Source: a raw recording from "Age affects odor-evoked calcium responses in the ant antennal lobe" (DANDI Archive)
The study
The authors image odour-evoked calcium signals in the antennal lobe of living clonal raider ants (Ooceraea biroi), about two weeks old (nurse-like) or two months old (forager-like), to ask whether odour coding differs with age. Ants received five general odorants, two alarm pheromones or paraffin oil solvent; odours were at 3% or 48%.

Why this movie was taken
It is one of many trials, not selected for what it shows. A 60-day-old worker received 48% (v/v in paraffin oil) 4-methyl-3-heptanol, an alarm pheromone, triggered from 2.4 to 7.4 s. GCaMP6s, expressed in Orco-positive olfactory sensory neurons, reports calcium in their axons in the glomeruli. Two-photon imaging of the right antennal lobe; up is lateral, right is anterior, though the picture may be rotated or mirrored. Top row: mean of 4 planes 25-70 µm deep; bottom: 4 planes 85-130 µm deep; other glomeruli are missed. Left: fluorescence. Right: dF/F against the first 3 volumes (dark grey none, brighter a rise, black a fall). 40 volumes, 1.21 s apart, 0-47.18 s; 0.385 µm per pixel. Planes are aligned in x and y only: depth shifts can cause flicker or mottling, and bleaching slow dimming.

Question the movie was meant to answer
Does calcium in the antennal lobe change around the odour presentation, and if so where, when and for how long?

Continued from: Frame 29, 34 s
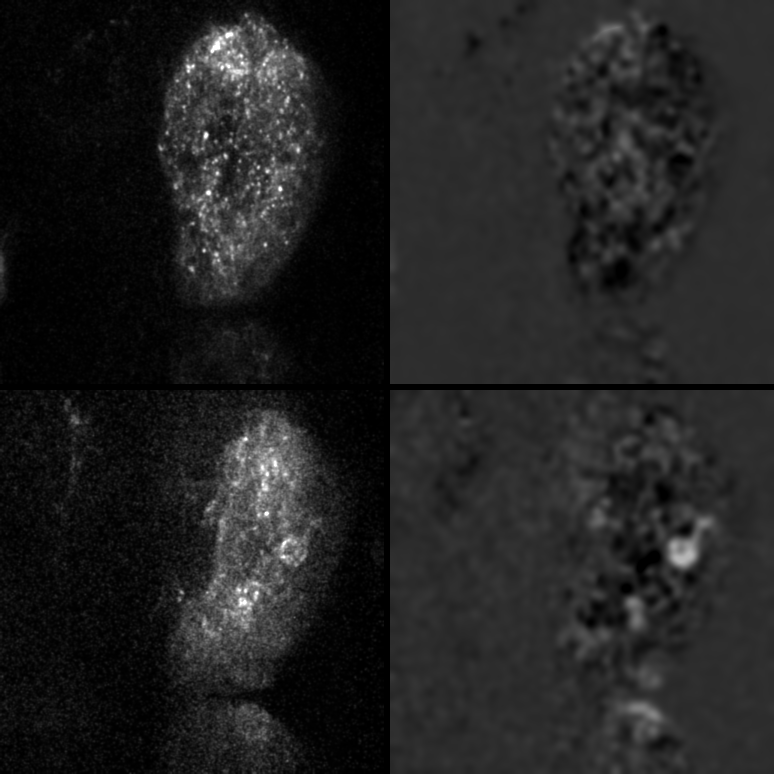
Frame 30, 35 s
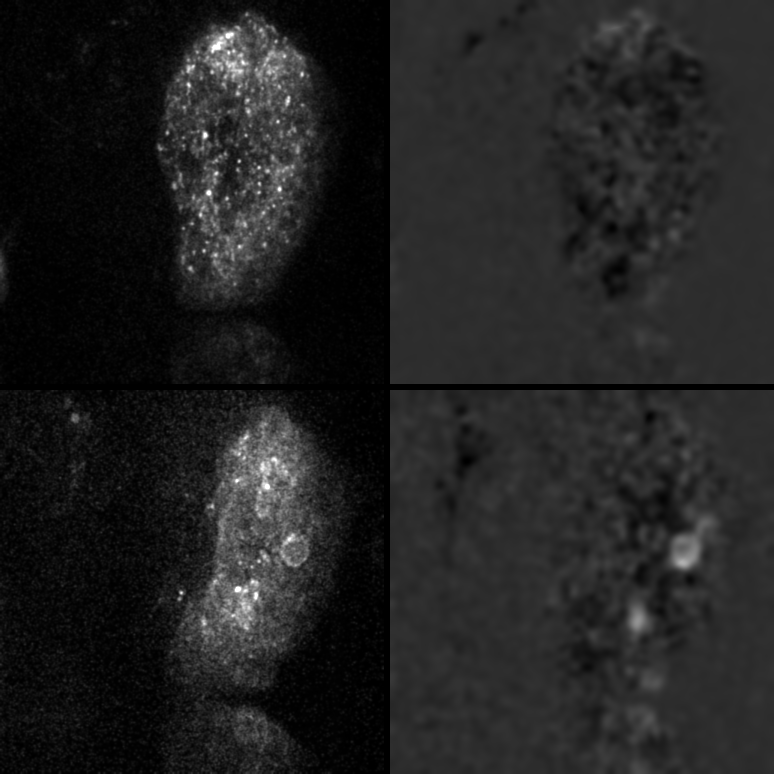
The mid-lobe sensory axons are still active almost 28 s after the valve closed: their two faint patches become one compact core within a single volume, so the splitting at 34 s was mostly displacement. The core is about a third dimmer than at 31 s in a comparable view, however, so calcium is also clearing from these axons. The lobe has probably moved back in depth, since mottling subsides at both depths and the rim-like signal in the probable other lobe fades as the core returns. A thin structure outside the lobe, on its posterior side, also darkens, which odour-driven input to these glomeruli would not explain.

The anterior glomerulus dims as its slice changes and its axon streak blurs, as at 31 s; at this depth it is steady at about half its plateau. Its raw fluorescence now forms a thin, nearly closed ring, with dF/F strongest along its medial edge. Seeing a ring in both tissue positions makes a terminal-rich outer shell more likely than a chance slice. No further superficial glomerulus has clearly joined the response.

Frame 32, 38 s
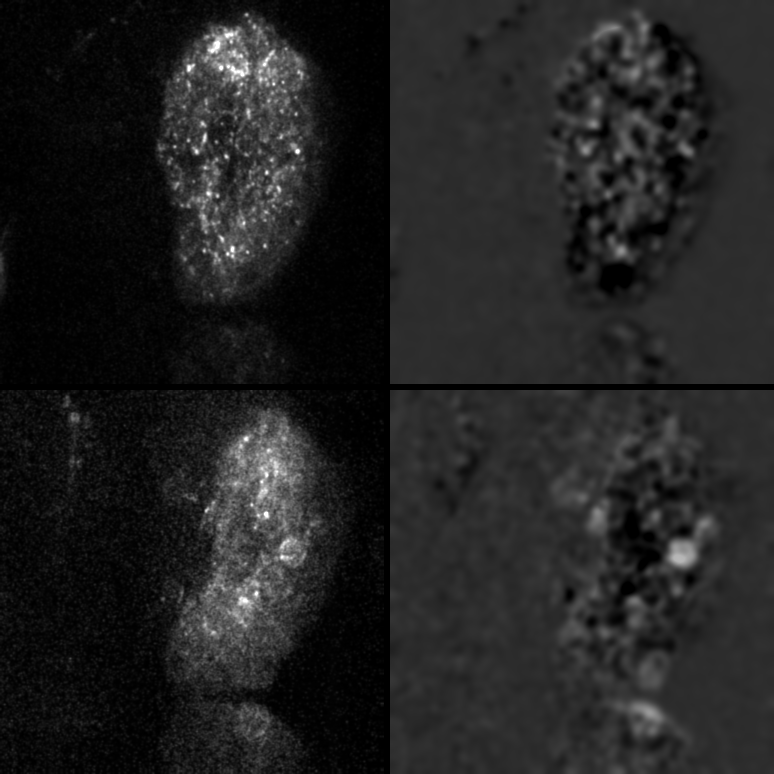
The anterior glomerulus's sensory axons remain active about 30 s after the valve closed. They change little at 36 s, at about half their plateau, while the mid-lobe core stays bright. Then, within one volume, the core breaks into faint patches as the medial response becomes larger and rounder and the probable other lobe shows a bright curved rim.

Mottling surges at both depths in that step, with a black hole at the medial end of the superficial planes, so the lobe has probably shifted in depth again, perhaps further than before. The anterior glomerulus now looks like a smaller, nearly filled disc rather than the dark-centred ring of 30 and 34 s. A slice grazing the top or bottom of a terminal-rich shell would look like this, but so would a different glomerular structure. Its brightening in this slice is displacement rather than renewed input. Compact rises along the posterior edge of the deep planes appear only with this shift, so they are probably displaced tissue, not late-recruited glomeruli.

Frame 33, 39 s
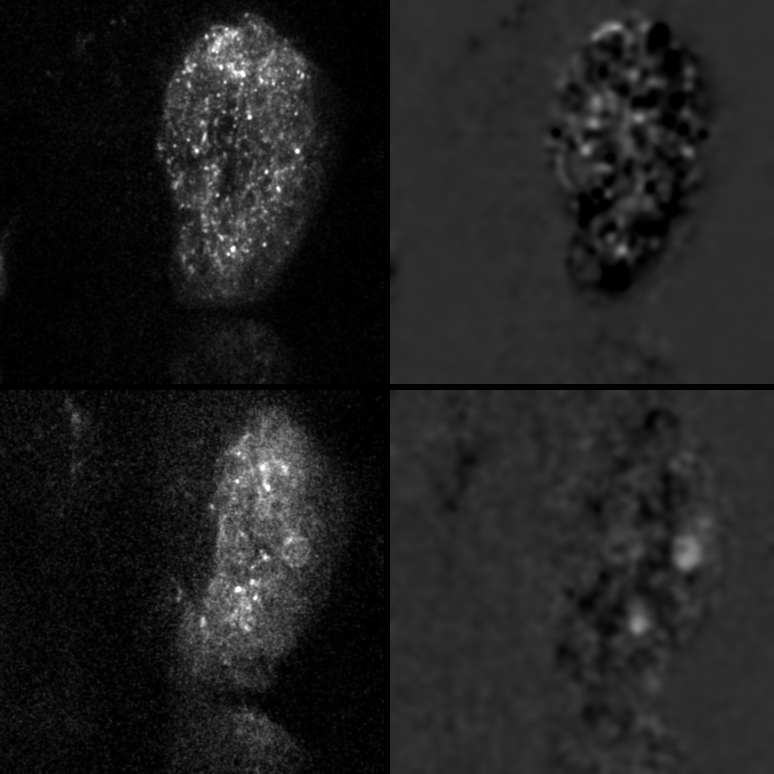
The mid-lobe sensory axons still hold raised calcium more than 31 s after the valve closed: faint patches at 38 s become one compact bright core with a dim lateral tail. In the same volume the medial response shrinks to a faint spot and the curved rim in the probable other lobe disappears, along with its ring in raw fluorescence. The lobe has probably moved back in depth. The compact posterior rises vanish too, which supports displaced tissue rather than late-recruited glomeruli.

The anterior glomerulus looks larger and rounder, with a small dim spot off-centre, and its axon streak fades. It dims, as it does whenever the core returns, but it is also a little dimmer than at 36 s, when the deep tissue lay at a similar depth. That suggests its calcium is still falling slowly, now to less than half its plateau. Unlike at 31 and 35 s, the superficial glomeruli stay strongly mottled while the deep planes quieten. The tissue may have stretched unevenly, or moved partway through the volume, since planes are probably scanned one after another.

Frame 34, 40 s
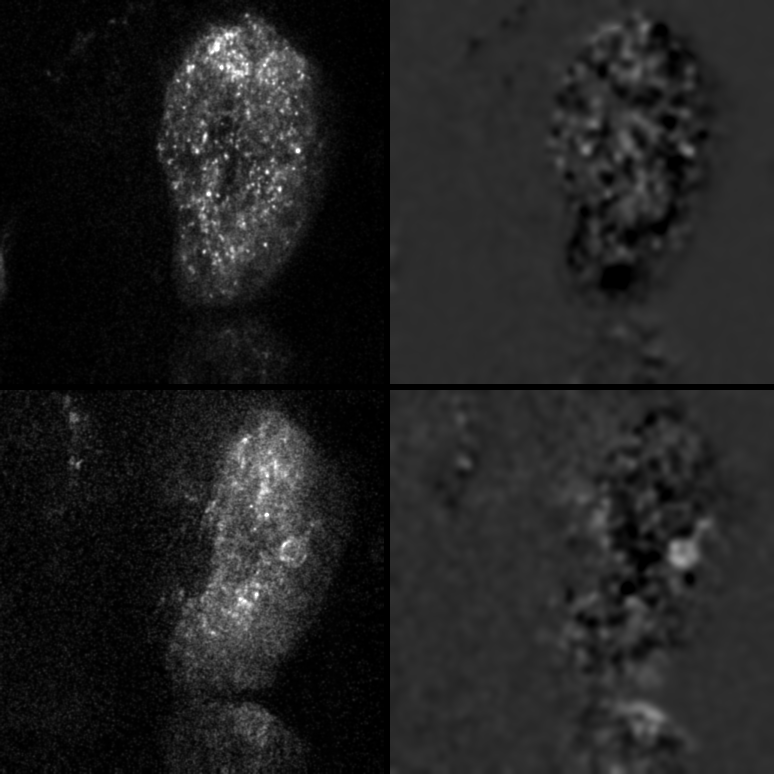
The anterior glomerulus's sensory axons still hold raised calcium more than 32 s after the valve closed, but their input is fading. Within one volume the outline tightens and the axon streak rejoins its lateral-anterior side. The mid-lobe core breaks into faint patches, while the medial response broadens and the curved rim returns in the probable other lobe. The lobe has probably moved back to about its 38 s depth, since the rises along the posterior edge reappear and the thin structure outside the lobe gains bright spots. In this matching view the anterior glomerulus is about a quarter dimmer than at 38 s, which is better explained by calcium clearance than by displacement. The loss of the core says little about clearance, because the core leaves the imaged planes at this depth.

Raw fluorescence now shows a thin ring around a dark centre, although dF/F nearly fills the glomerulus. A slice grazing the shell should look filled in both, so that explanation at 38 s is now less likely. More probably, the core holds few terminals, and their calcium rises by a similar proportion to that in the rim.

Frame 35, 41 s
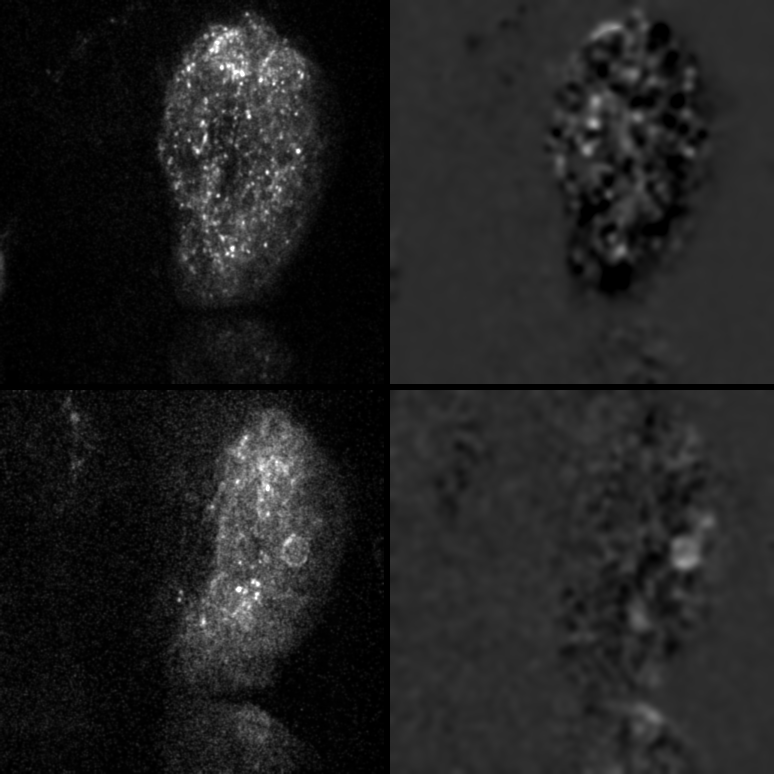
The mid-lobe sensory axons still hold raised calcium almost 34 s after the valve closed: a compact but dim core replaces the faint patches of 40 s within one volume. The posterior rises vanish and the medial response shrinks, so the deep tissue has probably moved back toward its baseline depth. The return looks incomplete, because the probable other lobe keeps a weaker rim and spot, and the outer end of the anterior glomerulus's axon streak stays bright while its link blurs. The core is only about half as strong as at 39 s, so an intermediate depth and calcium clearance probably both contribute.

The anterior glomerulus is also slightly dimmer than at 39 s, now little more than a third of its plateau, which favours clearance there. Its dF/F is strongest along its medial edge, while its raw fluorescence forms a thin, nearly closed ring, again consistent with a terminal-rich shell.

The superficial glomeruli become more mottled as the deep planes quieten, as at 39 s. The upper tissue seems to have stayed out of position since 38 s while the deeper tissue moved back and forth. Its new bright points mix with deep falls, including a persistent dark hole medially, so they are not convincing recruitment.

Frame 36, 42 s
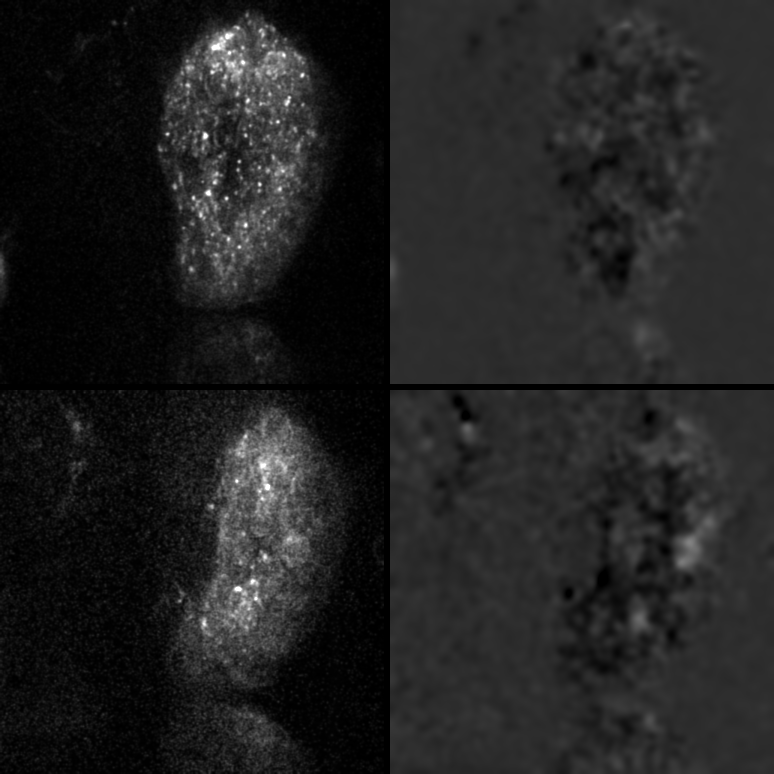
The two main sensory inputs still hold some raised calcium 35 s after the valve closed, but this volume shows how far they have recovered. The deep tissue has probably shifted in depth again: the anterior glomerulus becomes a notched, irregular patch, its raw ring dissolves and its axon streak blurs into a broad band, much as at 19 and 27 s. The probable other lobe also loses its deep rim and spot as a faint rise appears above them in the superficial planes, consistent with deeper structures entering the upper planes. The lost outline is therefore displacement. The brightness is not: across these three similar views the anterior response falls from about 70% to 54% to 27%, and the mid-lobe core from about 105% to 80% to 32%, so calcium is clearing as the drive from 4-methyl-3-heptanol fades.

The mid-lobe core stays compact while the medial response nearly disappears and falls spread through the deep planes. Superficial mottling drops sharply and its bright points vanish, so they were not recruited glomeruli. The upper tissue has probably moved back too, although a weaker medial fall remains.

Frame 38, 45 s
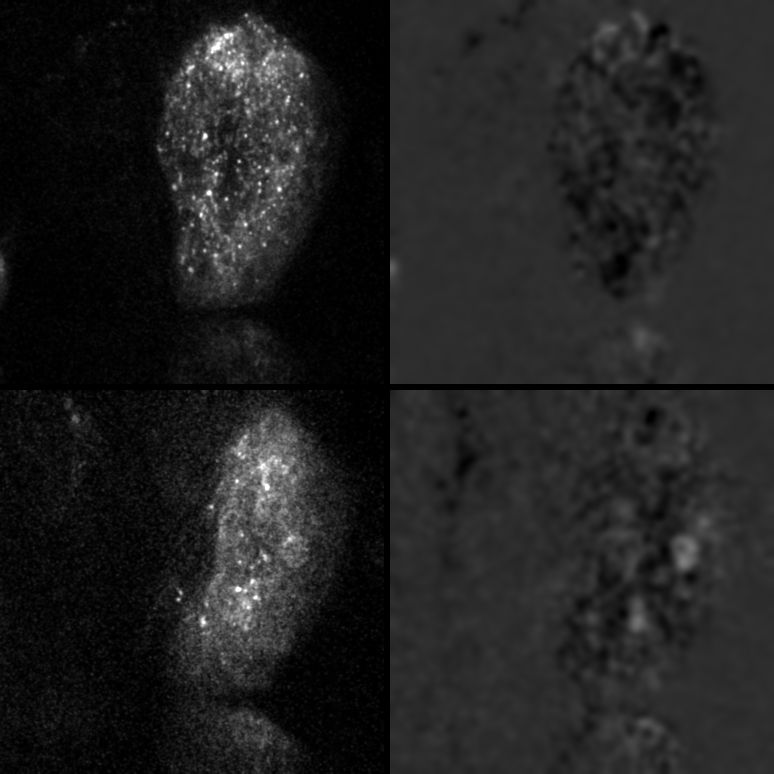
The two main sensory inputs still carry raised calcium more than 37 s after the valve closed, but both have fallen to about a third of their peaks, so recovery is well advanced though incomplete. The anterior glomerulus regains much of its rounded outline and a faint raw ring at 44 s and keeps them at 45 s, so the notch at 42 s was displacement; its brightness does not return with its shape, which points to calcium clearance. Its dF/F again surrounds a small dim spot, while the axon streak shrinks to a nearly detached point, probably because the axons now cross the imaged planes elsewhere.

The mid-lobe core persists and extends a dimmer tail laterally as deep falls ease. In the probable other lobe, a compact deep spot at 44 s becomes a faint curved rim at 45 s, yet the superficial rise remains. The simple exchange between depths I proposed at 42 s is therefore incomplete; the responding territory may span both slabs.

The superficial glomeruli show mostly falls, strongest laterally and medially, so movement, with slight bleaching, remains likelier than recruitment, apart from the faint lasting rise at the medial edge.

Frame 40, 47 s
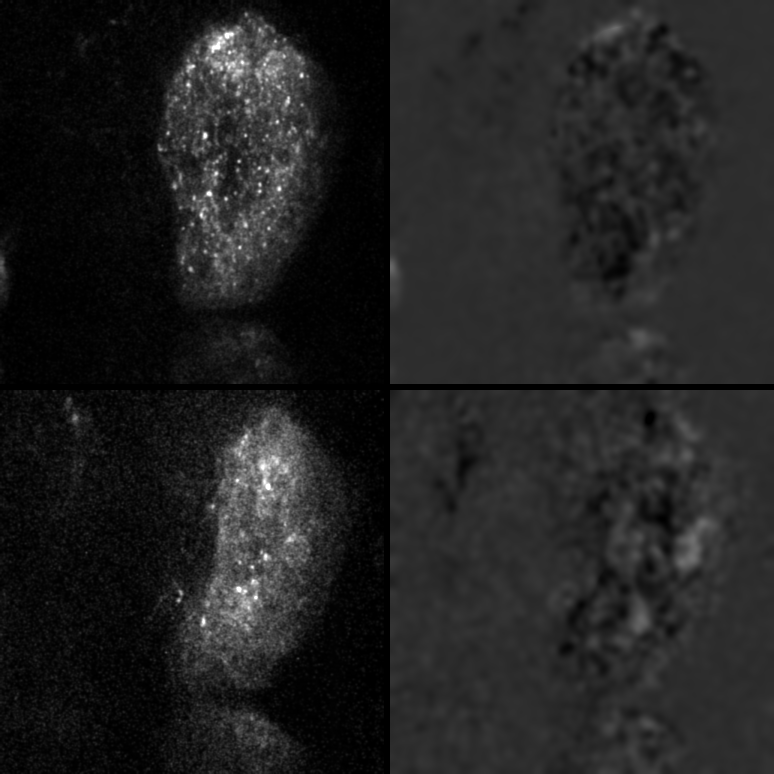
The sensory axons of the anterior glomerulus and mid-lobe core still hold raised calcium at the end, almost 40 s after the valve closed, but only about a third of what they held at their peaks. The anterior glomerulus keeps its ring at 46 s, then within one volume becomes an elongated patch continuous with its axon streak as its raw ring weakens, and the core becomes a dim wedge. These shapes resemble 19, 27 and 42 s, so displacement explains them, but it cannot explain the lower brightness in similar views. The rest of the deep lobe has lost only a few per cent, so bleaching cannot either. Faint deep rises beside the anterior glomerulus strengthen among spreading falls and are weak evidence of recruitment.

Across the movie, calcium rises from about 6 s in a few mostly deep territories, with a faint counterpart at the medial edge of the superficial planes, and outlasts the odour pulse by tens of seconds while slowly clearing. Lingering 4-methyl-3-heptanol or slow receptor release probably sustains firing, and a lasting depth offset from baseline could distort the late signal. This trial alone cannot separate those causes or show an effect of age.

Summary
Olfactory sensory neurons in the antenna detect odorants through receptors containing Orco, and calcium enters their axon terminals in the glomeruli as they fire. This lobe answered 4-methyl-3-heptanol sparsely. Until about 5 s, GCaMP6s showed only mottling. At 6 s a medial territory, a patch in the probable other lobe and one anterior glomerulus began to brighten. The medial and other-lobe axons rose fastest, half-way by about 6 s; the anterior glomerulus took until about 8 s and a mid-lobe core until about 9 s. The last two peaked after the valve closed at 7.4 s, at rises of roughly 75% and 100%.

The axons then recovered slowly and at different rates. The medial response fell from 15 s, the anterior glomerulus from about 20 s and the core from about 23 s. Repeated shifts in depth altered outlines from one volume to the next, but volumes with matching tissue views show the decline clearly. By 47 s both strong responses were at about a third of their peaks.

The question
Yes: calcium rises after odour onset, in a few mostly deep territories. The anterior glomerulus and mid-lobe core are the most secure. The medial response and probable other lobe are dim but rise in step with the odour. A faint lasting rise from 8 s at the medial edge of the superficial planes is probably the upper part of the medial territory; the strong superficial mottling, for example at 39 s, is movement.

The anterior response halves by about 31-35 s and the core by about 40 s. The rest of the deep lobe dims only a few per cent, so bleaching cannot explain this, but return to baseline was not captured. In the same ant, isopropanol gave no core response and at most weak drift in the anterior glomerulus. A second 4-methyl-3-heptanol trial repeated the early medial and other-lobe rises, but the anterior response was much weaker and the core was absent, perhaps because its planes lay differently. Odour specificity and an age effect remain unproven.

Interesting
1. The sensory input outlasts the pulse by tens of seconds, which could keep an alarm signal available to the brain. Long responses also occur in two other old ants given this odour. In moths, odour adsorbed to tubing prolongs receptor neuron firing, yet sustained activity remains when tubing is minimised (PMC11449909). Measuring odour at the antenna, recording from sensilla and trying 3% odour would separate lingering vapour from slow receptors.

2. The anterior glomerulus often shows a bright raw ring around a dim core, joined to a probable axon streak, while dF/F is nearly even across it. Sensory terminals may concentrate in an outer shell, leaving the core for other inputs. I am moderately sure, because rings recur in different tissue positions. Fine depth stacks with presynaptic and projection-neuron labels would test this.

3. The probable other lobe rises as early as this one's medial territory, sometimes as a glomerulus-sized rim, for example at 25 and 38 s. Matching glomeruli may receive parallel input from the two antennae. I am moderately sure it responds, but movement affects its shape. Imaging both lobes in full while stimulating or removing one antenna would test it.

